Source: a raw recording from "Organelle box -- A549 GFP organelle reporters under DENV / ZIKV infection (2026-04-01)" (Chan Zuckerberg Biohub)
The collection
Live A549 human lung adenocarcinoma cells, each well carrying one GFP-tagged organelle marker (SEC61B, TOMM20, EEA1 or CLTA), were imaged in 3D every 6 h on a spinning-disk confocal, uninfected or infected with Dengue or Zika virus, in replicate wells. It is a general resource for following organelles during infection; this field was not chosen for any event.

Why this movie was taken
It is one of 17 Dengue fields with this marker (well B3); Zika and uninfected fields serve for comparison. Left, grey: GFP-TOMM20, mitochondrial outer membrane, a maximum projection that may not span the whole cell depth, shown with gamma 0.7; the brightest parts can saturate. Right, grey: label-free phase of the same field, one plane. Scale 0.352 µm per pixel, each panel about 210 µm wide. Only 4 frames, at 0, 6, 12 and 18 h after the first; virus was added a few hours before filming, dose not given. No channel shows which cells are infected. Cells may move, divide or detach unseen between frames. Bleaching, drift and focus are not corrected.

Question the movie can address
Do the mitochondrial network, cell shape or cell number change over 18 h in a Dengue-exposed well, and if so, how and in which cells?

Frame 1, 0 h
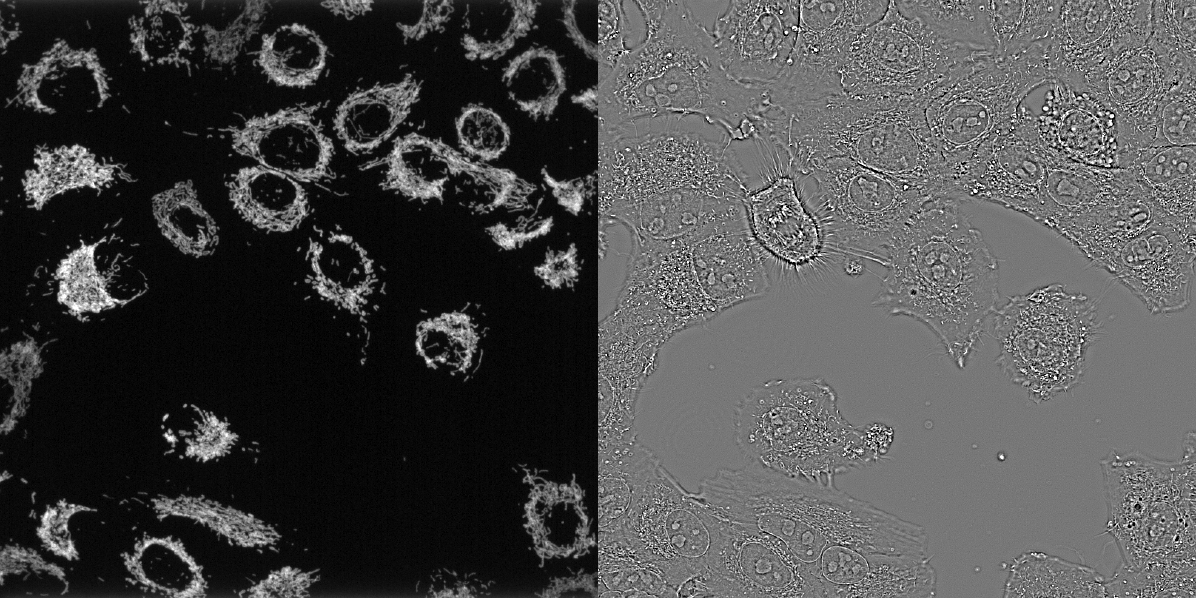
These A549 lung carcinoma cells carry GFP on TOMM20, a receptor of the outer-membrane complex that imports proteins into mitochondria, so the signal outlines the organelle but does not report its membrane potential. Mitochondria travel on microtubules and balance fusion by mitofusins against fission by Drp1. Dengue replicates on ER membranes that touch mitochondria, and in other work its proteins have been reported both to elongate mitochondria by restraining Drp1 and to cleave mitofusins, so either direction of change is plausible here.

A few hours after virus addition, most cells look healthy: flat, spread, with clear nuclei and nucleoli, forming a sheet around open substrate. Their mitochondria are mostly short-to-long tubules packed around the nucleus, with stragglers toward the periphery. The cells already differ. Some gather mitochondria in a dense cap on one side of the nucleus, and a cell bordering the gap has shorter, thicker pieces. One cell has pulled in its margin, leaving fine retraction fibres, yet keeps a dimmer tubular network; it could be entering division, moving or stressed. Another, crowded with granules, holds its mitochondria in a tight ring. None of this identifies infection, so this frame is the baseline.

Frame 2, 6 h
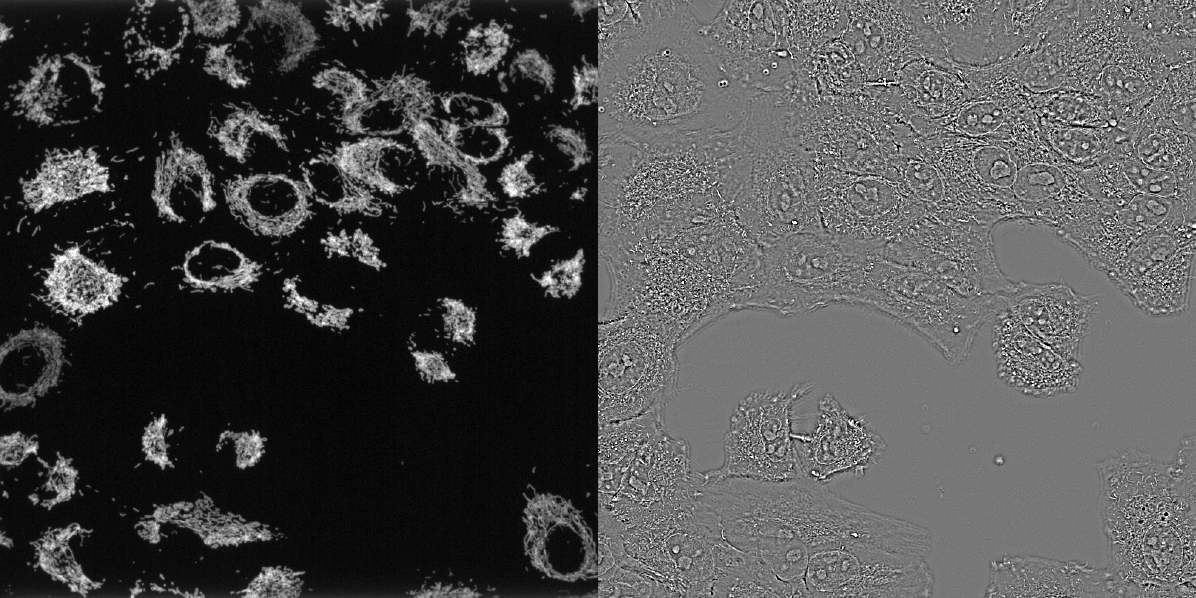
The population is still growing: several cells have probably divided since 0 h, and no widespread cell loss is evident. Two isolated cells make the clearest case. Each now has a pair of smaller neighbours in its place, with a mitochondrial cluster apiece carrying about half the parent's TOMM20 signal, as expected when cytokinesis partitions the organelle almost evenly. The gap-border cell has probably divided too, since two compact mitochondrial masses replace its single ring.

Both masses keep its short, thick elements, while nearby cells retain long tubules around their nuclei. In other cells, CDK1 activates Drp1 to fragment mitochondria at mitosis and fusion rebuilds them afterwards, so these pieces may reflect incomplete recovery, though the parent had them before dividing, which suggests a pre-existing state.

The two odd cells of 0 h did not die; they probably divided. Where the granular cell stood, two smaller nuclei lie against a straight shared border, each with its own mitochondrial ring, and most of the granules have gone. The retracted cell has given way to two flat cells with tubular networks, so its contraction probably preceded mitosis. Neither Dengue-driven elongation nor fragmentation is apparent across the field.

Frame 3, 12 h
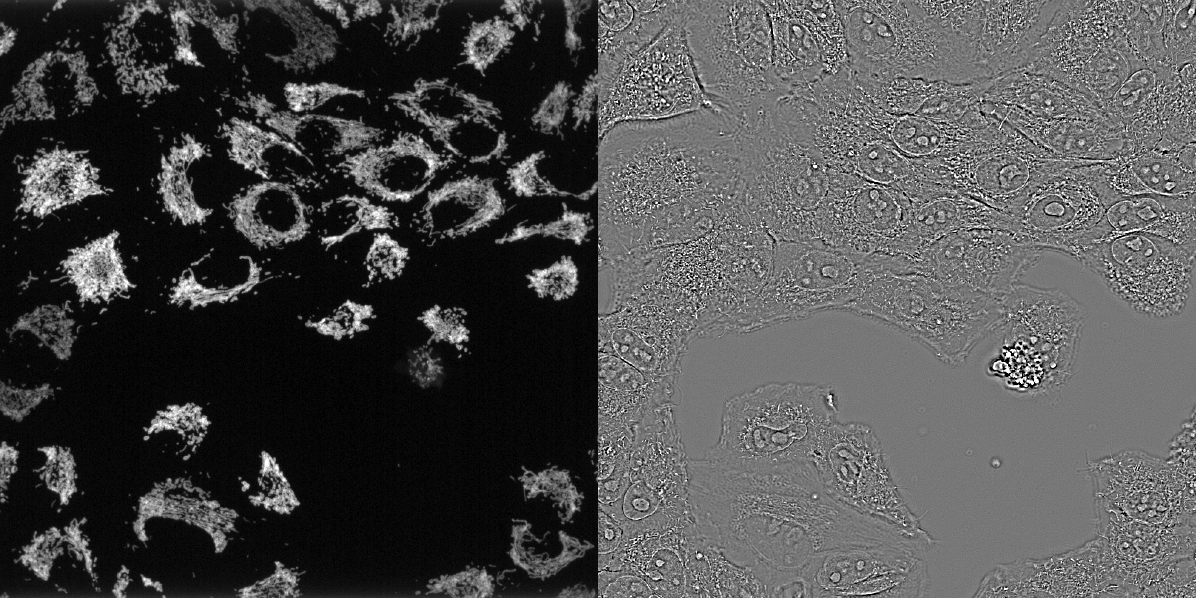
One daughter of an isolated pair is probably dying, while its sister stays attached and spread. The affected cell has rounded into a mass of refractile blebs, the form expected when caspases drive actomyosin contraction in apoptosis. Its TOMM20 signal is hazy and has fallen to about a third of its 6 h level while the sister's held, but rounding can lift mitochondria out of focus, so this does not prove protein loss. Dengue can trigger apoptosis, yet a single death could also follow a faulty division.

Elsewhere the cells keep growing. The other isolated pair has flattened, with clear nuclei and nucleoli, and its mitochondria spread into looser caps of short, thick pieces. Two cells with single mitochondrial rings at 6 h, including a dim one at the edge of the sheet, have probably divided: two clusters of similar brightness replace each ring. A large, flat cell of the sheet has pulled in its margin, leaving retraction fibres, and its nucleoli are no longer clear; its mitochondria still arch around the nucleus, only dimmer. It may be approaching mitosis or be stressed.

The gap-border daughters keep their short, thick mitochondria at least 6 h after division was inferred, making slow post-mitotic recovery a weaker explanation. Many neighbours remain tubular, so no field-wide Dengue effect is evident.

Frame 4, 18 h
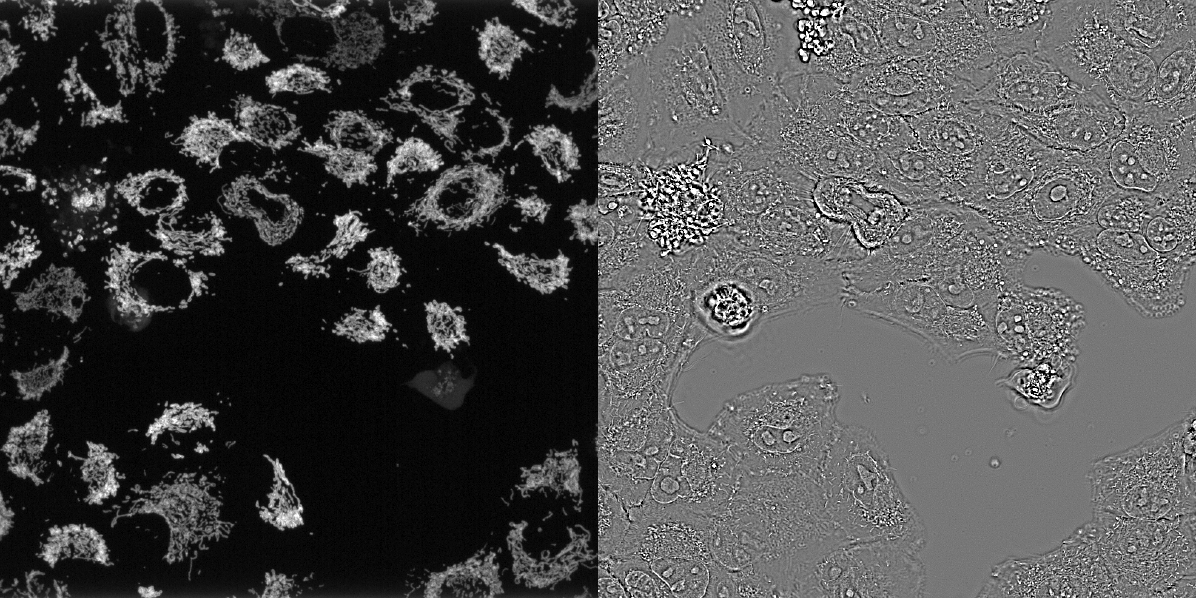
Cell death has risen from one cell to probably four. The daughter that was blebbing at 12 h has collapsed, and its TOMM20 signal is now a smooth haze with a few spots. This fits late death, with GFP freed from mitochondria or dead-cell autofluorescence.

A large cell in the sheet, which held a dense mitochondrial network at 12 h, has broken into refractile blebs. Its mitochondria are separate, apparently swollen dots around a central clump. Fragmentation and swelling usually accompany permeabilization during apoptosis, so they may follow the death program rather than precede it. A rounded, hazy body at the gap edge and a blebbed cell at the far margin also look dead. Deaths in separate places make one faulty division a weaker explanation. Dengue is plausible, but uninfected fields also hold occasional dead cells, and these numbers are small.

Growth has not stopped: beside the dead cell, two smaller cells with separate mitochondrial rings have probably replaced one, with its TOMM20 signal shared between them. The cell contracted at 12 h has given way to flat cytoplasm. Another has pulled in its margin around a bent nucleus yet keeps long, dimmer tubules, so contraction alone does not fragment them. Most survivors remain spread, some with shorter, thicker mitochondria, without a uniform field-wide shift.

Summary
TOMM20 marks the mitochondrial outer membrane in these A549 cells, where fusion, fission and transport along microtubules set the network's shape. Dengue builds its replication sites on ER that contacts mitochondria, so infection could alter that balance. At 0 h most cells were spread, with tubules around the nucleus, but shape and brightness already differed from cell to cell. By 6 h several cells had probably divided: two isolated cells were each replaced by a smaller pair that shared the TOMM20 signal almost evenly, and a granular and a retracted cell had probably divided too. Growth continued to 12 h, when one daughter rounded into refractile blebs and its mitochondrial signal became faint and hazy, probably apoptosis. By 18 h probably four cells were dead or dying, while division probably continued beside them. That daughter had collapsed, with diffuse signal as expected once the organelles break down, and a large cell in the sheet held separate, apparently swollen mitochondrial dots. Most survivors stayed spread and kept organised mitochondria, ranging from long tubules to short, thick pieces.

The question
Partly. Cell number rose through probable divisions in all three intervals, while death appeared in one cell at 12 h and probably four at 18 h. Mitochondria changed unmistakably only in dying cells, which became dotted or hazy as the cells blebbed. Survivors showed no uniform elongation or fragmentation: free mitochondrial ends stayed at 3.7 to 4.0 per 10 µm of network, close to in-focus uninfected fields (3.9 to 4.6), whereas they rose from 3.9 to 6.6 in the large dying cell. Shape changed by division and by contractions seen at 0, 12 and 18 h, the first two giving way to flat cells. Uninfected cells contract the same way, with dim tubules, and flat cells then take their place, so contraction is not a Dengue sign. Two uninfected fields held occasional dead-looking cells but no cluster of four, a contrast too small to assign the deaths to Dengue. No marker identifies infected cells, and six-hour gaps hide the order of events. A projection also makes small changes in length hard to judge.

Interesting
1. Two cells with especially dense, bright mitochondrial masses seem to persist undivided from 0 to 12 h, and dead or blebbing bodies lie at or near their positions at 18 h. Dense clustering might mark stressed, arrested or infected cells before death. Confidence is moderate for the large blebbed cell, which died in place, and low for the other, because the body lies beside a living cell that could itself be the survivor. Track cells every 10 to 15 min, stain for Dengue NS3 or double-stranded RNA afterwards, and compare many uninfected fields.

2. One daughter of an isolated pair died while its sister stayed spread through 18 h. The divergence is fairly clear, its cause unknown. The two had inherited similar TOMM20 signal (about 45:55), so a gross shortage of mitochondria is unlikely; a division error, unequal infection or chance variation in apoptotic threshold remain. Follow many sister pairs with caspase and chromatin reporters, with and without virus.

3. The gap-border cell had short, thick mitochondria before its inferred division, and its probable daughters keep compact pieces to 18 h. A heritable fission–fusion state or a shared edge environment could explain this. Confidence is moderate. Track lineages in 3D, measure fusion with photoactivatable matrix GFP, and inhibit Drp1.

